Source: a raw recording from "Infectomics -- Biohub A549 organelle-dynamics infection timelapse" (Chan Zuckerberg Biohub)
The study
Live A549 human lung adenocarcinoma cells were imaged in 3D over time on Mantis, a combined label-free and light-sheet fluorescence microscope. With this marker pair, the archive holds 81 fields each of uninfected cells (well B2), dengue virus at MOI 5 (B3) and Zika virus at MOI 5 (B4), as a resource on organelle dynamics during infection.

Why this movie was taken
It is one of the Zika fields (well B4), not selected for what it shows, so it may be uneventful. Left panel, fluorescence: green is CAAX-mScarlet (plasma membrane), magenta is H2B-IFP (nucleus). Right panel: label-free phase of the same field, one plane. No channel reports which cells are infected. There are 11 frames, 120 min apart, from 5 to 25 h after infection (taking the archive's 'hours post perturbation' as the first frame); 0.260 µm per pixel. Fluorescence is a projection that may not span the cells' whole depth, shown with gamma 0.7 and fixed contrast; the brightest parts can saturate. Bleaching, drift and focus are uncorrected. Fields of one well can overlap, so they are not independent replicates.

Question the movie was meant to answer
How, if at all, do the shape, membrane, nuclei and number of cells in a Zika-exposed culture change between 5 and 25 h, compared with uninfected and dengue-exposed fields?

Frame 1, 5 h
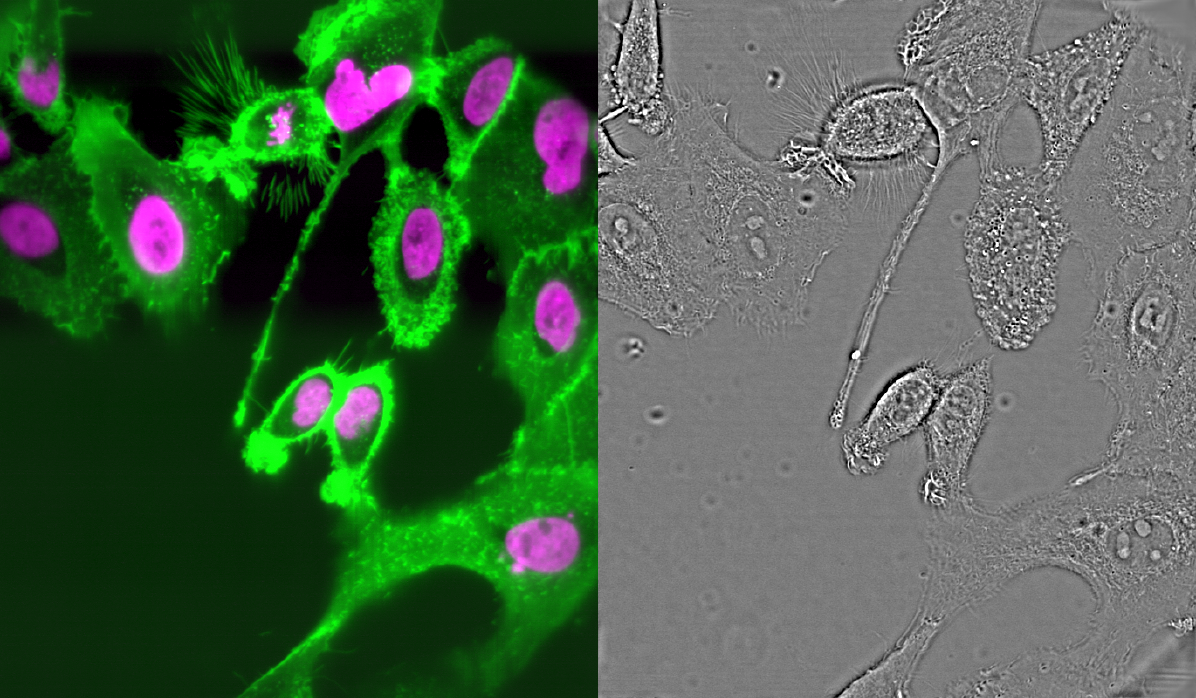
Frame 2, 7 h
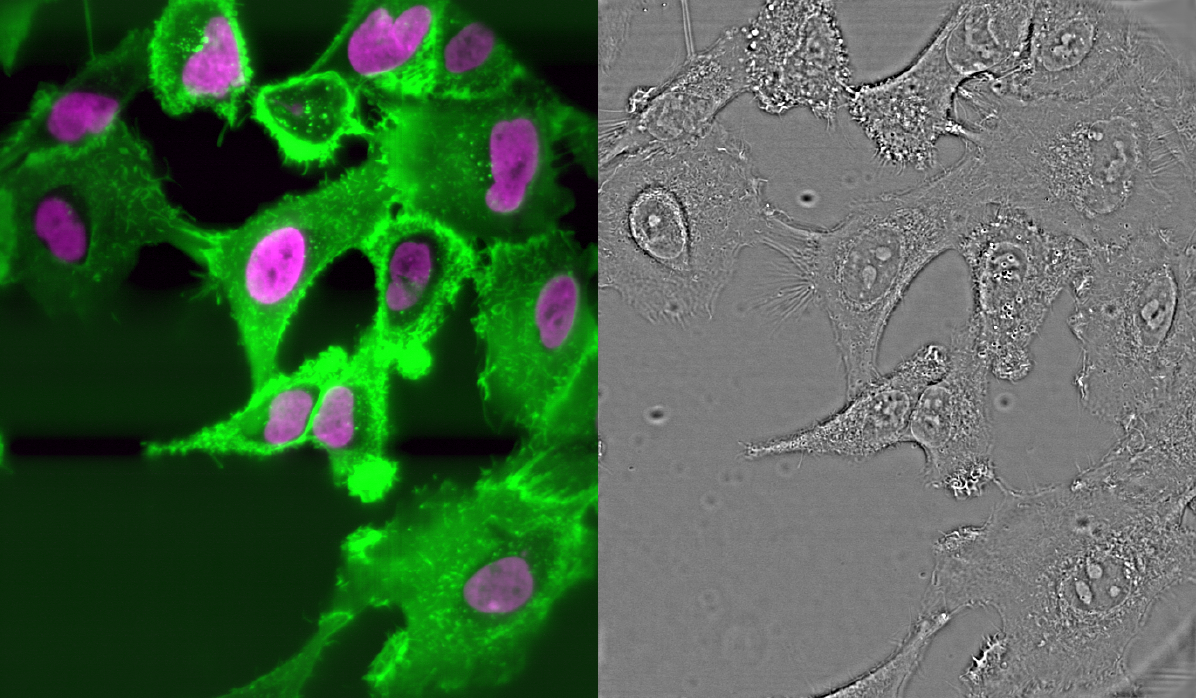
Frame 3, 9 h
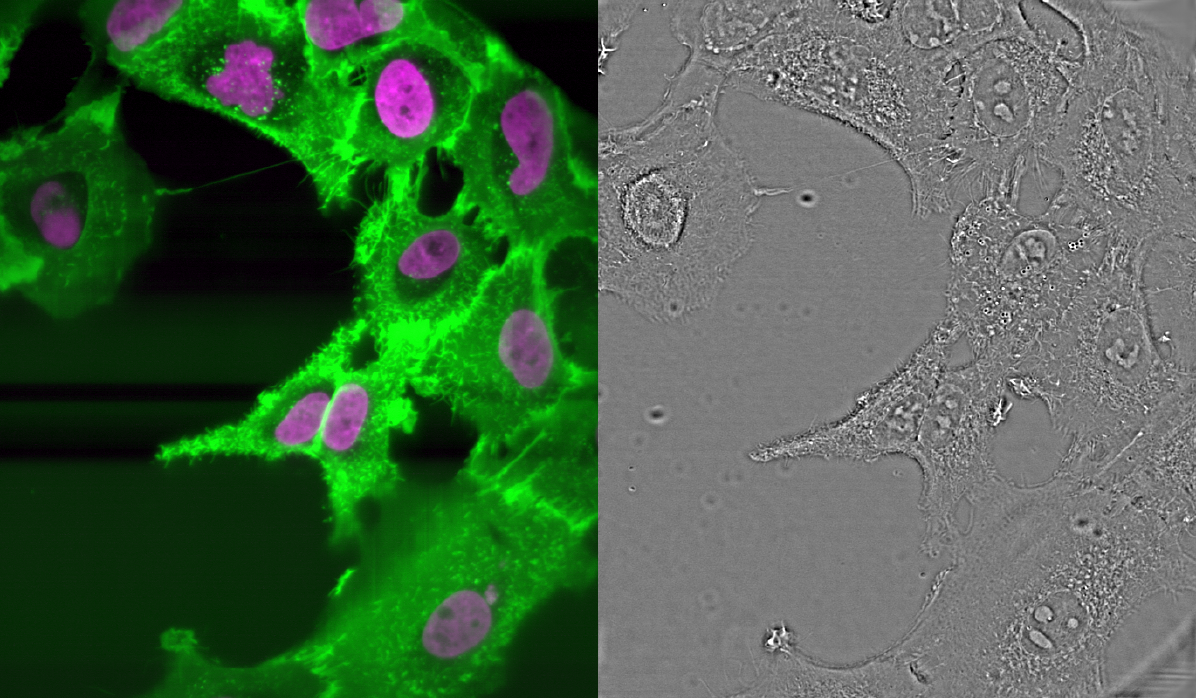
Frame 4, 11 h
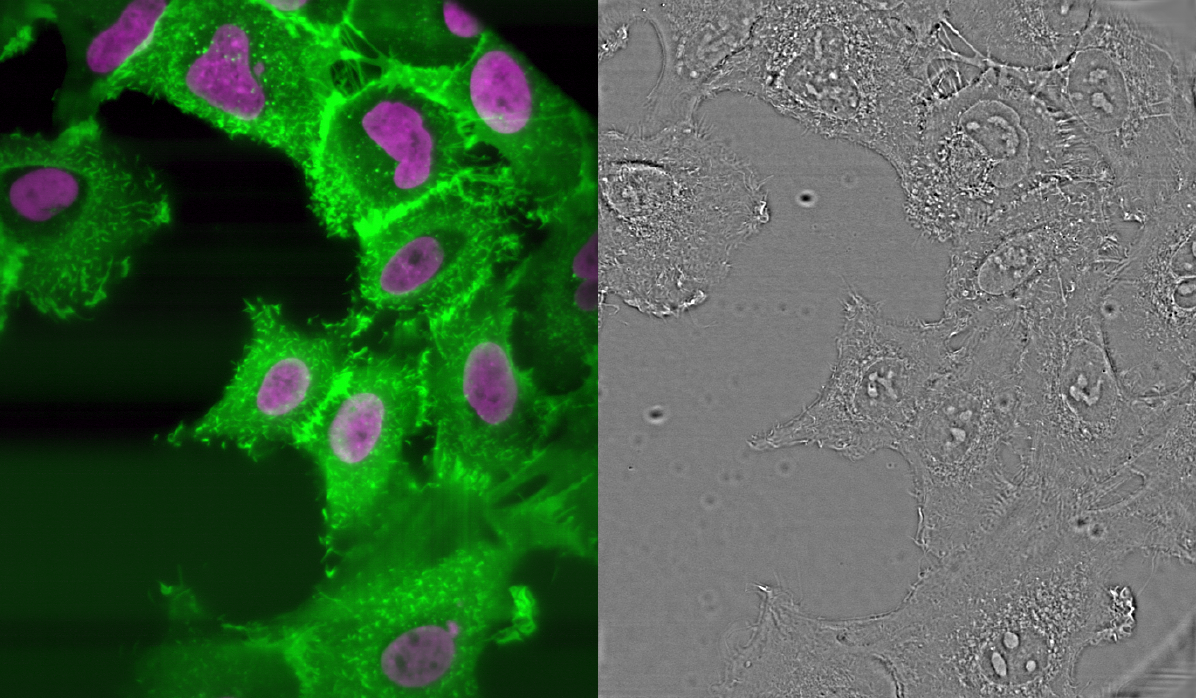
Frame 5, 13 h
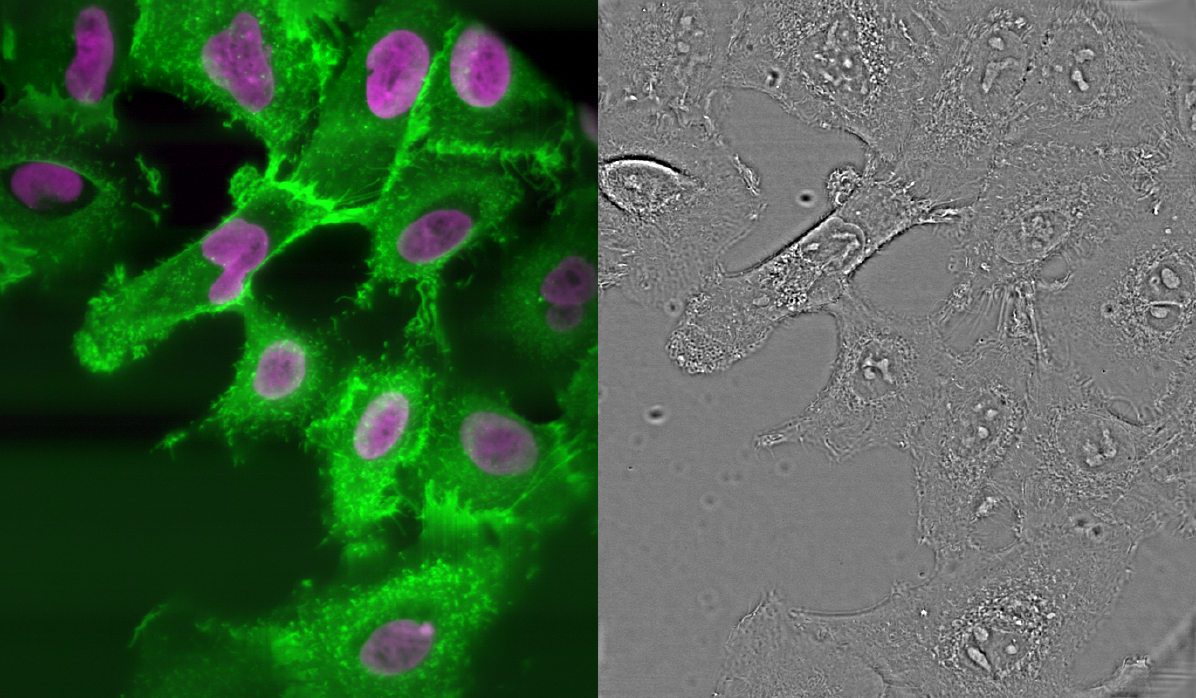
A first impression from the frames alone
Possible failed mitosis: most chromatin in one cell, an H2B-poor partner, a lobed nucleus, then death about 12 h later. Frames: a condensed H2B plate is present at 5 h. At 7 h two adjoining cells, both granular in phase and both with CAAX puncta, lie near that site. One has a bright notched nucleus and the other only a faint trace of H2B. No obvious non-mitotic neighbour at 5 h accounts for the notched nucleus. By 9 h the H2B-poor body is gone and a punctate cell with a single lobed nucleus remains. A misshapen nucleus stays in nearly the same place until 17 h, and the cell there is a blebbed corpse by 19 h. Inference: chromatin may have gone almost entirely to one side of a cleavage that then regressed, or the cell may have slipped out of mitosis. Death would then follow the division error, not necessarily the virus. The notes treat the mitosis and the death separately. Arrival of a neighbour from outside the field, or chromatin lying outside the imaged depth, could give the same sequence.

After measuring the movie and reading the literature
One division leaves a partner nearly chromatin-free
In one cell division in a Zika-exposed culture, nearly all the visible chromatin ended up in one of two cell bodies while the other showed only a tiny spot tied to it by a thin chromatin thread; whether the two bodies later merged, whether the cell died, and whether the virus mattered are not shown.

What cannot be tested comes first. The movie is a projection that may miss part of the cells' depth, sampled every two hours, without an infection reporter. A hidden partner nucleus, the merging of the two bodies, the later death and any effect of Zika therefore remain open; the projection alone could have produced the apparent near-absence of chromatin, but not the thread.

One cell is in mitosis at 5 h, rounded with retraction fibres and a ragged H2B plate. At 7 h two bodies with separate membrane outlines lie there. One holds a large notched nucleus; the other, where the mitotic cell had been, shows only a round 8 µm² H2B spot, joined to the notched nucleus by a thin H2B thread that the first reader did not report. The thread stands clear of background. CAAX is raised along a short stretch, but equally bright CAAX beside the thread gives only 16-17 levels in the H2B channel, against 31-44 on the thread. It is thus chromatin, and makes it likely that the bodies are sisters.

The spot has 0.8% of the neighbour's projected H2B. By 9 h one cell with one lobed nucleus is seen, with a bud and then, at 11 h, a micronucleus on the side of the former poor body. Failed segregation with a furrow is the best reading, and regression of that furrow about an even bet. Several measurements do not help it. The plate is saturated and measures far less H2B than the later nucleus. The nucleus matches two early daughters combined, but ordinary interphase neighbours are just as large. H2B falls and rises again between 7 and 11 h, the micronucleus is brighter than the spot, and the footprints do not decide. Clipped nuclei elsewhere keep a hidden nucleus at about 30%.

Death is not established: the nucleus is cut by the top edge from 15 h, a corpse is there at 19 h, and a spread cell with H2B lies at the edge at 21 h. A causal step from division error to death is unsupported.

This is 1 event in 1 of 6 movies; none of five others showed it, but divisions were not counted. The record is silent on mitosis. The nearest opened paper, PMC3343085, already shows chromatin bridges, nuclear strings and furrow regression; PMC11830093 shows collapsed anaphase, and PMC5180086 abnormal mitoses with Zika in neural progenitors. What remains is one extreme example in A549, worth checking in the z-stacks.

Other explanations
1. Ordinary bridge division, partner nucleus outside the projected depth, the spot being its tip or a bridge swelling (about 30%). For: clipped or partly missing nuclei elsewhere; the partner is thick in phase; the plate is under-measured. Against: a sharp round spot without diffuse halo; one nucleus afterwards.
2. No regression: the poor body detached, died or left the field between 7 and 9 h (about 40%; compatible with either chromatin reading). For: a bright neighbour seems to move about 55 µm in the same interval; unequal fragment brightness. Against: fragment on the expected side at 9-11 h.
3. Unrelated neighbour arriving from above (about 8%). For: nuclear size and H2B in the interphase range; top edge cut. Against: the thread enters the body at the mitotic site.
4. Mitotic slippage without furrow (under 5%). Against: two separate outlines.
5. Bleed-through, saturation or line noise as the thread (under 2%). For: CAAX locally raised at x270-273. Against: bright CAAX flanks give only 16-17 in H2B; oblique ridge.
6. Zika-induced error (cannot tell, about 10%). For: PMC5180086. Against: n = 1, no infection reporter, 5-7 h; tumour lines make spontaneous bridges (established knowledge).

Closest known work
Nearest: PMC3343085 (passages opened): in telomere-damaged mammary epithelial cells persistent chromatin bridges cause furrow regression 4.6-12 h after anaphase, binucleate tetraploid cells, or nuclei joined by a nuclear string. Same: string between sister bodies, possible regression. Differs: two substantial chromatin complements, known cause; here the visible partner chromatin is 0.8% and the single cell is seen within about 4 h of the plate.
PMC11830093 (passages opened): SRBD1 loss, filmed with H2B, gives anaphase failure with chromatin masses collapsing together, plus bridges. Same: probable single mass. Differs: induced depletion; no chromatin-poor partner in the passages read.
PMC5180086 (passages opened): Zika raises abnormal mitoses in neural progenitors (laggards, micronuclei, multipolar, progeny death; at least 500 mitoses per condition, 24-72 h). Differs: cell type, later time; no bridged chromatin-poor daughter in the passages read.
PMC12217976 (not opened; snippet): BLM-deficient cells with bridges abandon cytokinesis.
What is left as new: one extreme, uncounted example in A549; no new mechanism.

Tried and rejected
Mass balance from plate to nucleus: unusable, plate saturated and probably clipped. Doubling from nuclear size or H2B: inconclusive, interphase neighbours are as large. Thread as bleed-through: rejected. Bright round-nucleus cell at 9 h as the partner's nucleus: rejected, matches a neighbour followed from 5 h by brightness and nucleoli, though over large steps. Micronucleus segmentation at 9 and 13 h failed, merged with the nucleus. Footprint sum as proof of merging: inconclusive. Other threads: none convincing. Following the cell to death: broken at the top edge.

